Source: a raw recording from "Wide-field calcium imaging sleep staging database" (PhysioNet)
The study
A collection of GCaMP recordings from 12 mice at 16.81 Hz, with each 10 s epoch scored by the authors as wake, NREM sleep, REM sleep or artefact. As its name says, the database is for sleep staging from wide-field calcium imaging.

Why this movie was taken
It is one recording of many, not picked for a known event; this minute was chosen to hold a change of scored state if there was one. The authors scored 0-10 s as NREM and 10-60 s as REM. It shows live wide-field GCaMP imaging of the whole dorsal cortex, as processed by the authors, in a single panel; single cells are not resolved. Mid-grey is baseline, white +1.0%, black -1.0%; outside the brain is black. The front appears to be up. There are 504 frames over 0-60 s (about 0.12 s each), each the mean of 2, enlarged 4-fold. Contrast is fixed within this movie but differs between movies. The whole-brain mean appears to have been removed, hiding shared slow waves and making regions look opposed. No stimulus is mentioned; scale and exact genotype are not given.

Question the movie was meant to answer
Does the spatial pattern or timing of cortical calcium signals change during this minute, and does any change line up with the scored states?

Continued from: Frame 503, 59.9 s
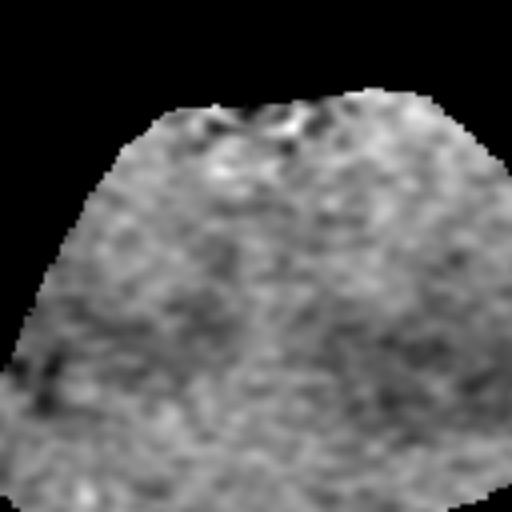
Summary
The sleeping mouse's dorsal cortex acts here as coupled regional populations whose summed GCaMP signal rises and falls with firing. Local excitation probably ignites each burst, callosal and thalamic links probably coordinate the hemispheres, and adaptation probably ends it. In scored NREM, one-sided frontal activity (0.7-2.7 s) was followed by a frontal low with raised parietal cortex near 5.4 s. The minute's strongest event, a bilateral frontal-motor burst (6.6-8.9 s), came with a deep parietal low, and sensorimotor activity followed. After a lull near 10.1 s, a more one-sided frontal rise came at 11.0 s, just inside scored REM. Frontal and sensorimotor bursts recurred at 13.7, 18.4 and 19.9 s, followed by a staggered frontal low phase (about 21.7-24 s) and recovery by 25.5 s. Posterior populations led around 30-35 s and 50-55 s, and frontal low phases recurred at 37-39 s. Paired parietal lows appeared between 42.4 and 49 s, with several interruptions. A broader, weaker frontal burst peaked near 58.3 s and faded by 59.9 s. Mean removal probably exaggerated many of these oppositions.

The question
The movie answers this partly. Spatial patterns clearly change, often within a second, in both scored states, and no abrupt change falls at 10 s. The front-back layout of the NREM burst at 7.9 s returns at 11.0, 13.7, 18.4 and 58.4 s in REM. Slower differences do appear, but later. Regional contrast averages about 0.25% in NREM (0.21% outside the large burst) and from 10 to 15 s, then falls to about 0.16% after 20 s. Patterns have lost their resemblance to themselves after 2 s in NREM and at 20-30 s, but keep some of it at 10-20 s and after 30 s. Compact occipital foci and parietal lows without a strong frontal burst appear only in scored REM, but they start 20-40 s after the switch. In other mice, cortex-wide calcium events also last about 0.9 s, and slow oscillations are strongest in REM (PMC9653484), so brief alternation need not be leftover NREM. Shared slow waves are hidden by mean removal, so their loss cannot be judged. Ten seconds of NREM and epoch scoring limit any comparison.

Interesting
1. Posterior cortex forms paired active foci at 31.2 s and 52.6-52.9 s while motor cortex is low. This matches the occipital pattern that dominates REM and follows pontine waves in other mice (PMC9653484). In another mouse of this database scored NREM then REM, a stronger version also begins about 20 s into REM, though a weaker one occurs in its NREM. I am confident of the foci, but unsure of their source or REM specificity. Compare their rate and delay across many bouts, with retinotopic mapping and pontine recordings.

2. The hemispheres enter a frontal low phase about 1 s apart and leave it about 0.5 s apart (21-24.5 s), although over the minute frontal cortex of the two sides is strongly correlated with little or no lag. Coupling therefore seems to loosen occasionally. I am moderately sure, from one clear event. Silencing callosal neurons should make such lags longer or commoner if the callosum recruits the slower side.

3. Regional contrast falls by about a third between 15 and 20 s. It could reflect a gradual entry into REM, or the absence of one large burst by chance. I am fairly sure of the fall, but not of its cause. The other NREM-to-REM mouse shows only a smaller drop before its posterior activity grows. Align many transitions, with the mean kept and haemodynamics checked, to local field potentials.

